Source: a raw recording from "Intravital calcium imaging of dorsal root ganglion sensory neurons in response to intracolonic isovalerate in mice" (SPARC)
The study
The authors image sensory neurons in the intact, surgically exposed L6 dorsal root ganglion of live mice under isoflurane, with the spine stabilised. Isovalerate (200 µM) is delivered into the colon through a rectal catheter. Both sexes are recorded; a separate group gets the 5-HT3 receptor antagonist alosetron 10 minutes beforehand. The collection was made to ask whether isovalerate in the colon affects these neurons and whether serotonin signalling is involved.

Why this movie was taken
It is one of many recordings, from the group given isovalerate enema without alosetron, and was not chosen for what it shows. Confocal; grey is the calcium sensor GCaMP6s in NaV1.8 neurons (brighter when calcium rises). Single panel, 434 frames at about 1 per second, from 0 to about 440 s; 1.66 µm per pixel, 512 by 512 pixels. Lightly smoothed, gamma 0.7, one contrast for the whole movie. Movement is not corrected, so shifts can change apparent brightness. When the enema is given, and whether this file covers baseline, delivery or a later step, is not recorded.

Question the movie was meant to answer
Does calcium in the ganglion neurons change during the recording, and if so in which cells, when and how?

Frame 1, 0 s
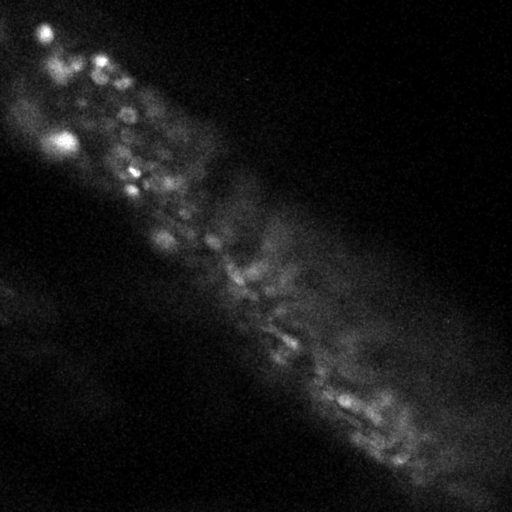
The L6 dorsal root ganglion holds the cell bodies of sensory neurons, each with one axon that splits toward the periphery and the spinal cord. NaV1.8 marks mostly nociceptors and other small to medium afferents, and only a minority of L6 neurons are expected to supply the colon. From other work, isovalerate, a microbial metabolite, stimulates enterochromaffin cells to release serotonin, which can excite nearby nerve endings through 5-HT3 receptors. Spikes that reach the soma open voltage-gated calcium channels, so GCaMP6s should brighten rapidly and fade over seconds. The recording asks whether any somata do this.

The ganglion's labelled neurons now show very unequal signal. Rounded somata crowd one end, and several have a dim centre inside a brighter rim, as expected when the sensor is kept out of the nucleus and cytosolic calcium is not overloaded. A few somata are far brighter, which could mean active firing, high sensor expression or raised calcium in stressed cells; one frame cannot separate these. Elongated profiles farther along are probably axons, and the hazy glow comes from cells out of focus. This frame gives the reference for later changes, though not necessarily a pre-stimulus baseline.

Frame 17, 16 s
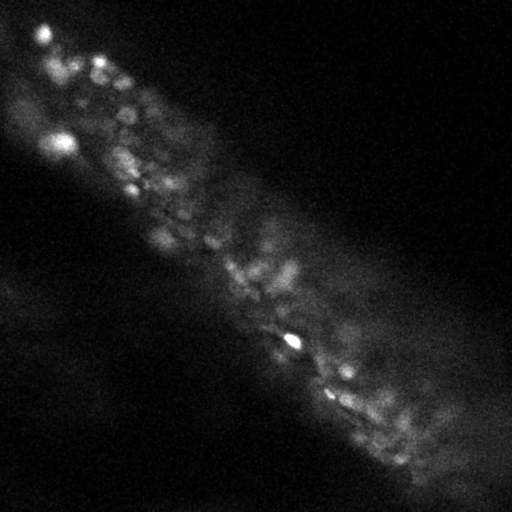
Calcium now rises almost together in several neurons. The clearest is a teardrop-shaped profile midway along the ganglion, which flares at 4-7 s, fades close to its lowest level by 12 s, then flares again at 15-16 s. A fast rise and a decay over seconds fit GCaMP6s reporting short spike bursts, with voltage-gated channels admitting calcium that pumps and buffers then clear. Its compact body, about 30 by 18 µm, tapers toward a thin process, so it is probably a small soma with its axon stem, not just an axon as I suggested earlier.

Between 14 and 16 s others join: a larger, blurred two-lobed profile nearby, a compact profile nearer the crowded end, a round soma, a small spot and a further soma toward the far end, and one soma in the crowded cluster. So many onsets within 2 s are unlikely by chance, which favours a shared drive: a common afferent stimulus, movement of the tissue exciting the cells, or coupling within the ganglion. Sideways movement is only about 1 µm and most neighbours do not change, so focus is a poor explanation. A small soma in the crowded cluster, brilliant at 0 s, falls by about half to 11 s and partly recovers, so it too probably has changing calcium, while the two brightest somata at that end stay steady. Nothing ties the activity to isovalerate; spontaneous or mechanically evoked firing is equally possible.

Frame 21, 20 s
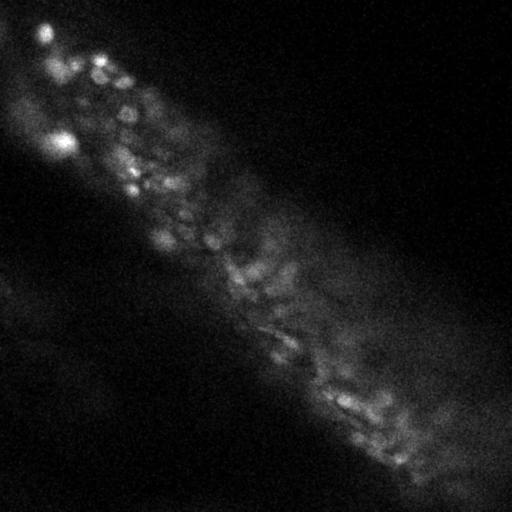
Most neurons that flared together are now clearing their calcium together. The teardrop-shaped cell dims steadily from its 16 s peak to near its earlier resting level by 20 s. The round soma and small spot farther along lose most of their signal within about 2-3 s, and the larger blurred profile also fades. Pumps, exchangers and mitochondria probably remove the calcium, although GCaMP6s's own slow unbinding sets part of this pace.

The near-synchronous rise and fall in separate cells supports a brief shared input, such as movement or a common afferent stimulus. The crowded cluster keeps its own timing: its responding soma holds a plateau to 19 s and only begins to fall at 20 s, so it probably kept firing for longer, while the small bright soma beside it regains signal from 18 s. The brightest somata at that end hold steady, so their signal looks like high sensor expression or sustained calcium, not discrete bursts.

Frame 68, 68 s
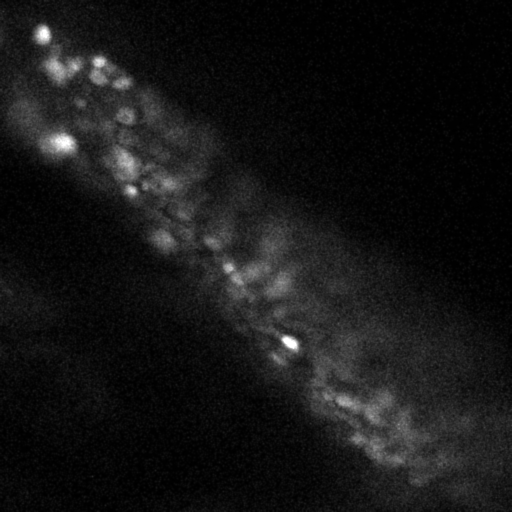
The teardrop-shaped neuron keeps returning to a high-calcium state through repeated bursts of firing. It is very bright at 23-27 s, rises again at 36 s and at 42-46 s, flares briefly at 55 s, and is very bright from 64 to 68 s, falling toward rest between most of these. The bursts at 36 and 42 s run together because the second arrives before GCaMP6s has decayed.

A larger soma in the crowded cluster is also active. It rises briefly at 26, 34, 41 and 46 s, then climbs at 53-54 s to about twice its resting signal and holds there to 68 s. It overlaps ring-like neighbours, which seem to fill in when it lights up; a plateau this steady fits sustained firing, with calcium entry matching removal, better than a change of section. One lobe of the blurred profile fires without the other at 42 and 64 s, so the lobes are probably two cells. A far-end profile flares at 40 s, and the compact profile nearer the crowded end lights up at 68 s. The small soma that was brilliant at 0 s has dimmed by 28 s and stays low.

Two bright somata at the crowded end are slowly dimming, through falling calcium, bleaching or drift in depth, while the brightest holds. Activity is selective, probably ongoing, and not attributable to isovalerate.

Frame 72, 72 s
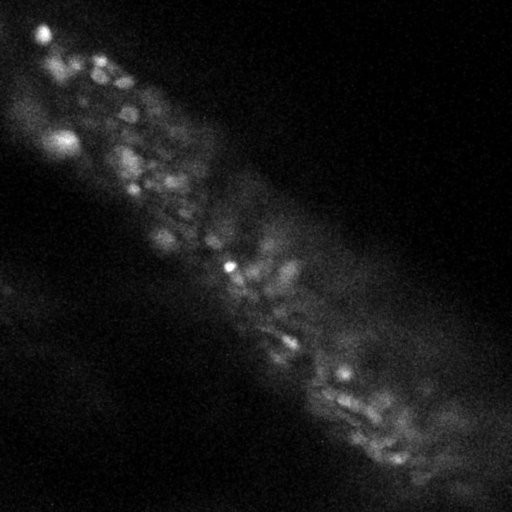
Activity is now passing between neurons in a staggered order. The teardrop-shaped cell clears calcium from 68 s, losing over half of its extra signal by 70-72 s without reaching rest, while the compact profile nearer the crowded end climbs steadily to a strong peak by 71 s. The signal at 68 s was the start of this longer rise, which probably reflects continued spiking with calcium entering faster than it is removed. Its steady climb despite back-and-forth tissue shifts argues against focus alone.

The round soma beyond the teardrop cell, nearly invisible at 68 s, emerges at 69-70 s and is bright by 71 s. The small spot that flared with it at 16 s stays at rest, so the two need not be the same neuron or always share an input. Because the teardrop cell is falling as the round soma rises, a single trigger for all the active cells now looks less likely. In the crowded cluster the larger soma holds its high-calcium plateau, so its firing probably continues.

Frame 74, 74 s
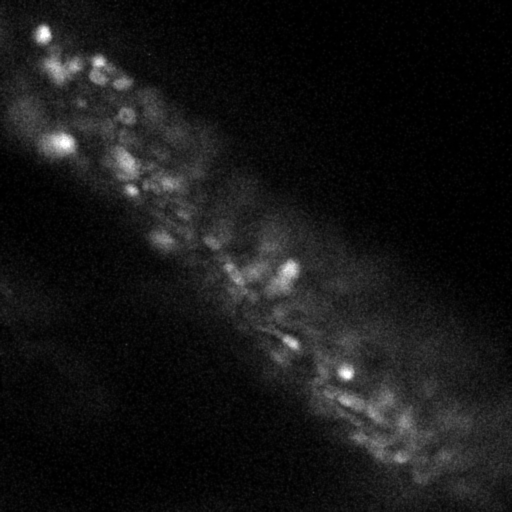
Activity keeps moving to different neurons. The compact profile nearer the crowded end collapses from 72 s to near the level of its neighbours by 74 s, faster than it rose. Its firing has probably stopped, at least for now, and a small cell's high surface-to-volume ratio would help pumps clear calcium quickly. The elongated profile beside it shows clearly once the glare is gone, so the plane has not been lost and focus is an unlikely cause.

The round soma meanwhile climbs through 74 s, so calcium entry there still outpaces removal. The larger blurred profile brightens from 72 s and sharply at 74 s, most strongly in the lobe that was silent at 42 s, which supports two overlapping cells. These lobes and the round soma also flared together at 16 s, so a shared input is plausible, although here the round soma leads by about 3 s. The further soma that joined them at 16 s begins to brighten at 73-74 s. The teardrop cell shows no new burst and holds an intermediate level, while the larger soma in the crowded cluster stays on its plateau.

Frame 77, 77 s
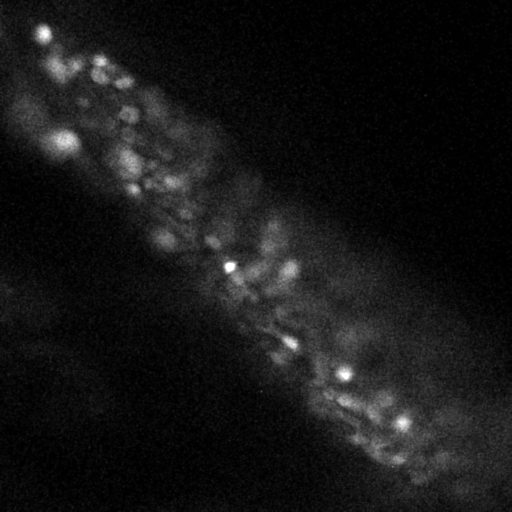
Several neurons are firing repeatedly, each on its own schedule. The teardrop-shaped cell starts a new burst, jumping in brightness at 75 s, holding through 76 s and falling by 77 s. Its process stays visible throughout, so a focus change is an unlikely cause. The compact profile nearer the crowded end rekindles at 75-76 s and is very bright by 77 s, only about 6 s after its last peak. Its firing had therefore probably paused rather than ended, with renewed spikes reopening calcium channels.

Beyond the round soma, a soma that was only faintly raised at 74 s brightens strongly over 75-77 s. It also flared at 16 s, and it is a different cell from the small spot, which lies over 100 µm away and stays silent. It starts about 5 s after the round soma, which now holds a plateau where calcium entry and removal roughly balance. The larger blurred profile decays, one lobe more completely than the other. So the round soma, one lobe and this further soma have fired in sequence, the same set that flared almost together at 16 s. A shared drive with different delays, or spread between cells, would fit; the teardrop and compact cells look more independent. The trigger remains unknown.

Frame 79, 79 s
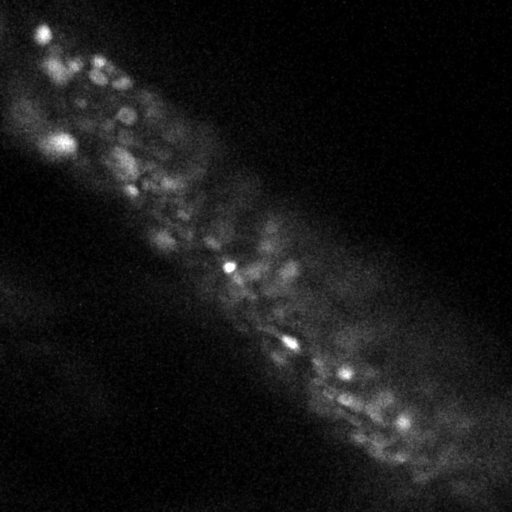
The teardrop-shaped neuron fires again before it has cleared its last calcium load: it is still dim at 78 s, then jumps to a strong peak at 79 s, only 3-4 s after the previous burst. With bursts this close, GCaMP6s cannot return to rest, as when its 36 and 42 s bursts merged. The compact profile nearer the crowded end holds near its maximum from 77 to 79 s, so spiking probably continues, although display saturation could hide further changes.

The round soma and the one beyond it dim slightly, as does the larger blurred profile, so calcium removal now outpaces entry there and these cells do not share the teardrop's new burst.

In the crowded cluster, the larger soma stays near twice its resting signal, now about 25 s after it climbed there. Its neighbours' dim nuclear centres remain masked for as long as it is bright, so the filled-in look is best read as overlap with this active cell, not calcium entering their nuclei.

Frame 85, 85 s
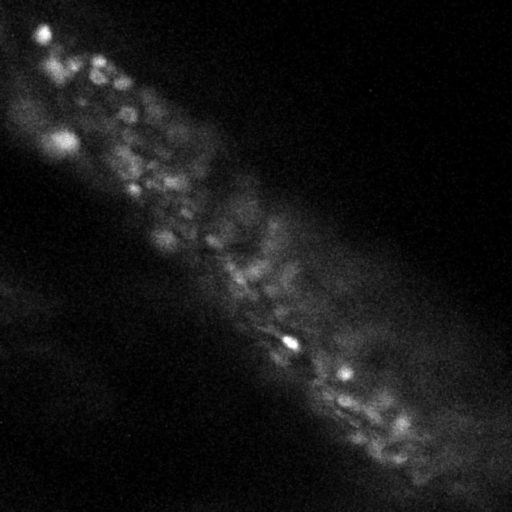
The two most active neurons now diverge: one stops firing and clears its calcium, while the other fires again. The compact profile nearer the crowded end falls from its 79 s plateau to a small residue by 82 s and blends into its neighbours by 83-84 s. The elongated profile beside it stays visible throughout, so calcium removal explains the fall better than lost focus.

The teardrop cell stays bright to 81 s, dips at 82 s, then rebounds at 83-84 s and remains bright at 85 s. Its last three rises, at 75, 79 and 83 s, are about 4-5 s apart, suggesting rhythmic bursting or a repeating input. The tissue's own shuttling, sampled at one frame per second, repeats about every 2.7 s and is almost unrelated to the cell's brightness, so movement is unlikely to make this rhythm.

The round soma dips at 81 s and rebounds at 82 s, and the soma beyond it recovers slightly at 84 s, so both probably fired again on the way down, close in time to the teardrop. The blurred profile keeps fading. In the crowded cluster, the larger soma's long plateau ends: it falls steadily from 81 s to near rest by 85 s, as expected when sustained firing stops.

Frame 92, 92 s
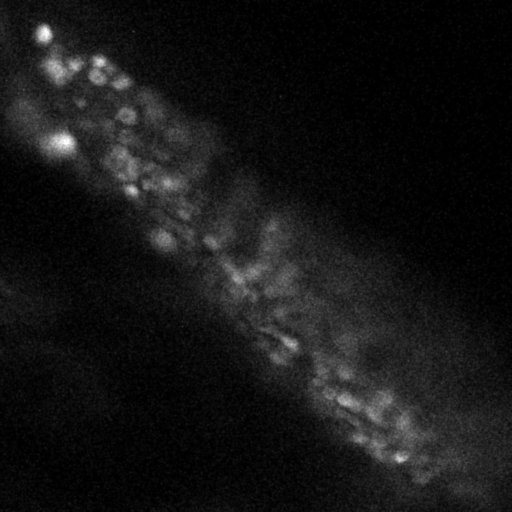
The round soma beyond the teardrop cell is clearing calcium without a fresh burst: it fades from 85 s, still stands at about twice its resting signal at 89-90 s and is nearly down by 92 s, so pumps and exchangers are outpacing entry. The soma beyond it fades too.

The teardrop cell dims to 88 s, is very bright again at 89-90 s, then falls to 92 s, when it is dimmer than at 88 s. Its peaks since 75 s are about 5 s apart. This rhythm is slower than the tissue's back-and-forth shifts and does not follow them, and neighbouring somata do not pulse with it, so it is probably rhythmic bursting, intrinsic or driven by a repeating input.

The larger soma in the crowded cluster, quiet since about 85 s, makes one brief rise at 89-90 s. A small profile near the far end brightens at 92 s, but it has flickered by nearly as much since the start, so this is no clear response. The compact profile nearer the crowded end stays silent.

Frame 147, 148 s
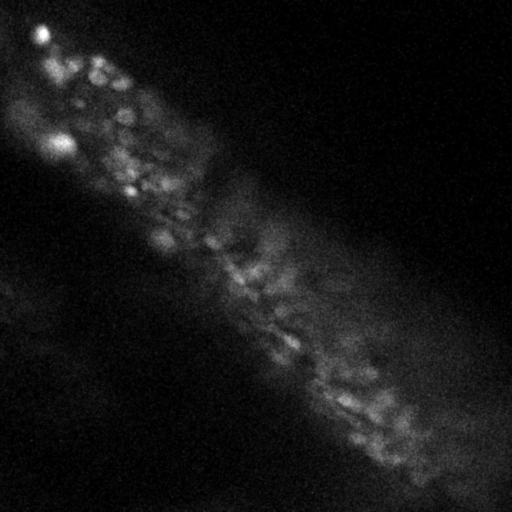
The network is quieter than before 92 s, but several neurons still fire. The teardrop-shaped neuron gives shorter bursts at 96 and 107 s, rests for nearly 20 s with a weak rise at 126 s, then discharges for about 10 s: its body jumps at 134 s, stays at its maximum to 143 s and decays to a third of that by 148 s. A plateau that long needs continued spiking, with calcium then cleared over several seconds. Its process keeps a constant signal and its neighbours hold steady, so focus cannot explain the rise.

At 125-126 s the round soma and the soma beyond it flare within a second of each other, to about three times and twice rest, with a fainter far-end cell joining. The round soma and the further soma also flared together at 16 s and in sequence at 70-77 s, so they probably share an input or influence each other.

The larger soma in the crowded cluster fires briefly at 108 and 112 s and again from 137 to 147 s, and the small soma that was brilliant at 0 s makes modest rises at 129 s and from 139 to 148 s. The compact profile shows no new peak. Activity stays selective, without the ganglion-wide recruitment a strong common stimulus might produce.

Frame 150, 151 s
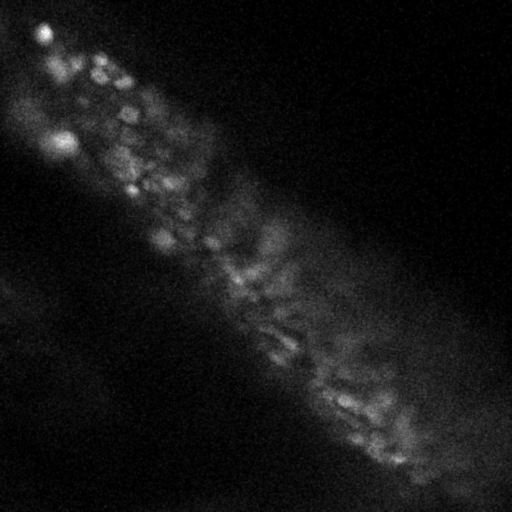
The ganglion is in a lull: no large transient starts between 148 and 151 s. The teardrop-shaped cell keeps falling toward rest while its process signal is unchanged, so it is still clearing the load from its long discharge and has probably not fired another large burst. A few isolated spikes could still be hidden, because they would add little signal against the haze.

The larger soma in the crowded cluster makes one last small rise at about 150 s and sinks at 151 s, and the dim nuclear centres of the ring-like cells it overlaps come back into view. Their reappearance therefore probably marks falling calcium in the overlying cell, though tissue movement contributes to frame-to-frame changes.

The small bright spot below them has scarcely changed for the last minute and has been bright since the start. That is far too long for a single GCaMP6s transient, so high sensor expression, raised resting calcium or ongoing firing is more likely.

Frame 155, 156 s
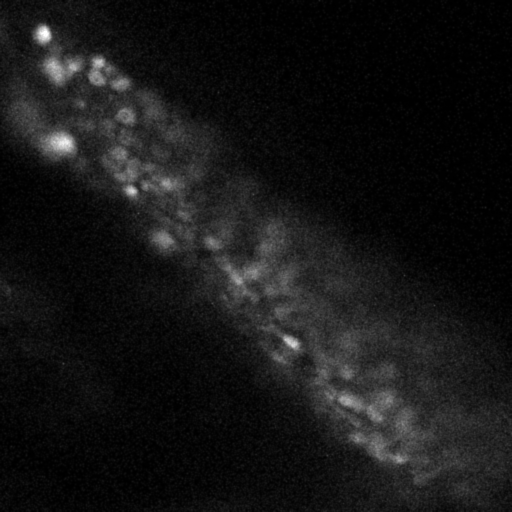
The teardrop-shaped neuron ends the lull almost alone with a new spike burst. Its body is dim through 153 s, jumps to a strong peak within one frame at 154 s, stays nearly as bright at 155 s and has lost about half the gain by 156 s. This sharp onset and slower fall suit a brief volley that opens voltage-gated calcium channels, followed by pumping and buffering while GCaMP6s slowly releases its calcium. The process stays visible before and during the peak, and neighbouring cells do not brighten with it, so focus is a poor explanation for this rise.

The round soma rises slightly at 155-156 s, by about a third of its resting signal, which could be a spike or two. No other neuron clearly joins, which favours intrinsic firing or an input private to the teardrop over a shared stimulus. The small spot in the crowded cluster remains bright, supporting sustained calcium or high sensor expression over a single transient. The larger soma there has returned to rest, and the ring-like neighbours it had masked show their dim nuclear centres again.

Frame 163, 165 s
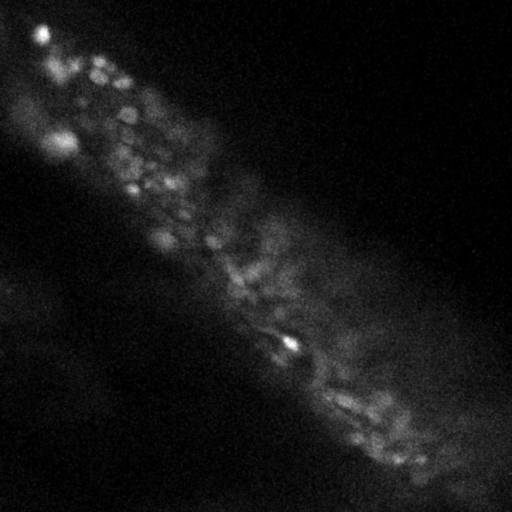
The teardrop-shaped neuron clears one calcium load and then fires a second burst about 10 s after the 154 s peak. Its body fades through 158 s, with a slight bump at 159 s, stays low at 161-163 s, then is bright at 164 s and brighter still at 165 s, as expected if renewed spiking reopened its calcium channels.

Tissue movement offers a useful check here: the ganglion makes the same sideways shift, about 2 µm, at 160 s and again at 165 s, so the optical section is probably similar. The teardrop is dim in the first and bright in the second, so this rise reflects calcium rather than focus.

A small profile at the far end, at rest until 160 s, rises at 161-162 s to nearly twice its resting signal and holds to 165 s. A rise that outlasts several back-and-forth shifts is probably a calcium response, sustained by continued firing. The round soma beyond the teardrop settles back to rest, and the crowded cluster stays quiet.

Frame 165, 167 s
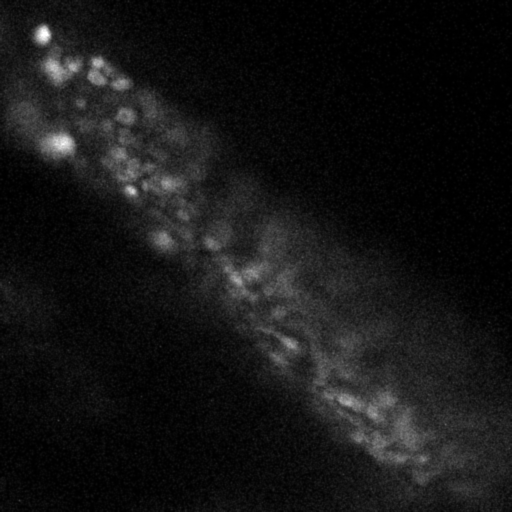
The teardrop-shaped neuron has stopped bursting and is clearing its calcium: its body falls from very bright at 165 s to moderate at 166 s and close to its resting level by 167 s. Losing about three quarters of the gain in 2 s is somewhat faster than the fall after the 154 s peak, as expected if this volley was shorter and left less calcium for pumps and buffers to remove. Changing focus may add to the apparent speed.

No other neuron starts a large transient. The small far-end profile still stands at about one and a half times its resting signal at 167 s, after the tissue has shifted back, so its slow response continues and is not just a product of that shift. The small spot in the crowded cluster stays bright through the same movement, which again suggests sustained calcium or high sensor expression.

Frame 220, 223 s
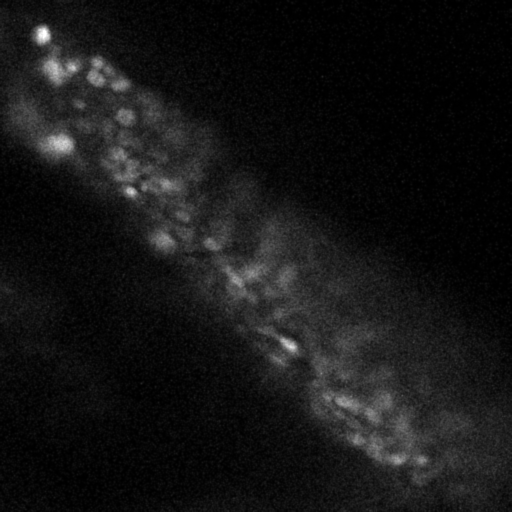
The teardrop-shaped neuron rests for about 20 s and then resumes bursting, and several other cells fire with their own timing. Its body reaches rest by 170 s and stays there to 191 s, so the pause is real. It then fires at 192-195 s and more strongly at 198-201 s, gives a weak rise at 209 s, a clear burst at 218-219 s, and is climbing again at 223 s. Bursts grouped between silent intervals suggest slow changes in its excitability or its drive.

A small far-end soma, little active since 40 s, fires briefly at 195 and 203 s and then climbs in steps to almost four times rest at 216 s, the largest response there since the start. Its far-end neighbour, raised at 162 s, rises again around 185 s and from 221 s. The two lobes of the blurred profile fire separately, one at 190 and 200 s and the other at 203 and 209 s, which confirms two cells, and the soma beyond the round one joins weakly at 203 s.

Neither the compact profile nor the round soma responds. Recruitment is therefore wider than the teardrop alone but still staggered, and it gives no sign of a single new stimulus.

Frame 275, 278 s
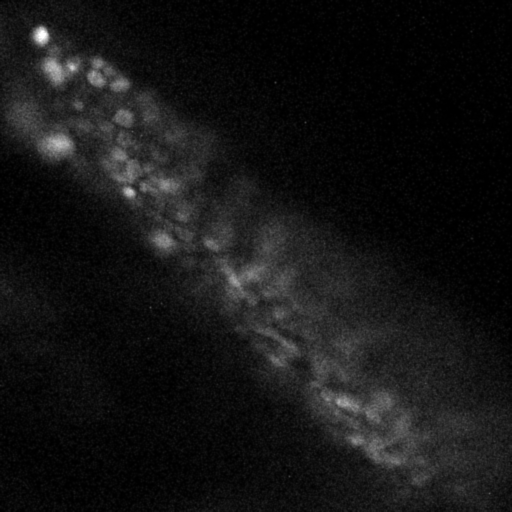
The teardrop-shaped neuron fires a last run of strong bursts and then falls silent. It peaks at 224, 229 and 233-234 s, about 5 s apart as around 75-90 s, clears its calcium by 240 s and stays at rest to 278 s. This is already its longest pause.

At 228 s other cells flare together: the round soma rises within a second to over three times rest, and the soma beyond it, one lobe of the blurred profile and a faint far-end cell join it within about a second. The same cells flared together or in close sequence at 16 and 70-77 s, and most of them at 126 s, so they behave as a loose group that probably shares an input or is coupled within the ganglion. The far-end profile that was rising at 223 s peaks at 228 s too, but decays slowly to about 245 s.

After 240 s only small events remain, including brief rises in a soma near the crowded end at 245 s and in one lobe of the blurred profile at 268 s. The process beside the teardrop keeps the same signal whether the body is bright or dim. That could mean little calcium enters the axon, or that it is a neighbouring fibre. The large soma at the ganglion's edge is dimming slowly, so it is not steady.

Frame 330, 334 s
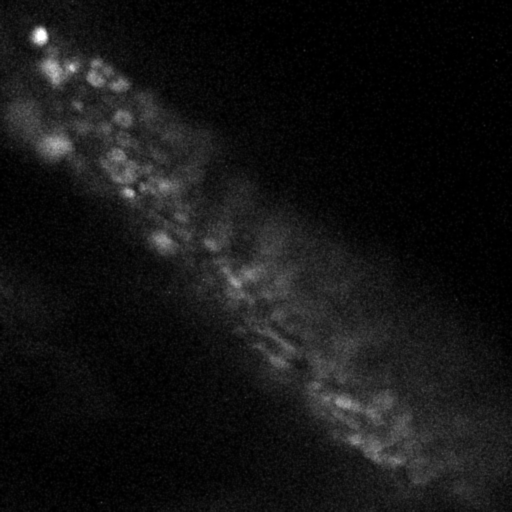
The teardrop-shaped neuron has nearly stopped bursting, and the ganglion is much quieter. From 241 s it stays at rest in every frame except for one brief, half-sized transient at 320-322 s, whereas before 240 s it was clearly raised for more than half the time. Its drive may have waned, or its excitability may have fallen: inactivation of sodium channels and sodium build-up are thought to limit prolonged firing in C-fibres [PMC5012686]. Bleaching is a poor explanation, because its resting signal hardly changes and it can still produce a transient.

A different cell next to it is active. The paler, elongated body beside the teardrop doubles its signal at 283-285 s, holds it to about 300 s and then fades, a slow response suggesting sustained firing. A soma nearer the crowded end rises at 280-287 s to more than twice rest, and a small profile between the teardrop and the far-end group flares for a second or two at 294 s. Faint profiles beside the teardrop's process and at the far end fire small transients every few tens of seconds.

The compact profile and round soma show no response. In the crowded cluster, dim nuclear centres stay visible without any gain in signal, which argues against calcium overload there. No delayed, widespread recruitment has appeared.

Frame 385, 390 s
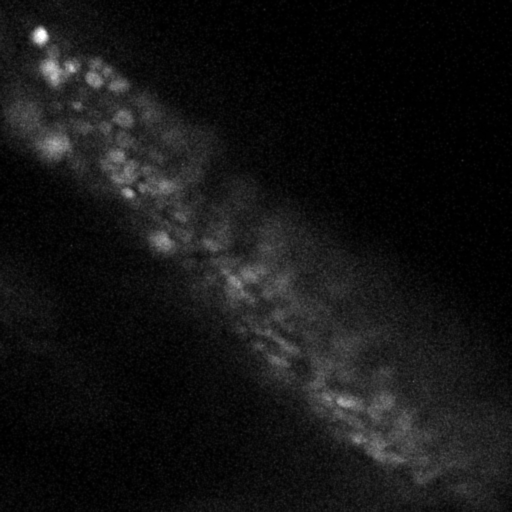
The teardrop-shaped neuron stays in its low-calcium state, with no burst in any frame from 335 to 390 s, so its slowing is well established. Its process and steady neighbours remain visible, so gross loss of focus is unlikely. Waning drive and reduced excitability both remain possible.

Other neurons are not silent. A small profile beside the teardrop's process fires at 358 and 363 s, reaching about twice its resting signal, its strongest events so far; it has fired weakly at intervals since early in the recording. A dim profile in the far-end group keeps producing small, regular transients, here at 340, 365 and 385 s, one every 20-25 s, as it has since the start. A pacemaker-like firing pattern or a slow repeating input would fit, and neither cell follows the larger group. A profile near the compact one brightens for a second or two at 372 s.

The round soma stays at rest. No wider recruitment appears, but with the enema's timing unknown, this quiet cannot show that isovalerate had no effect.

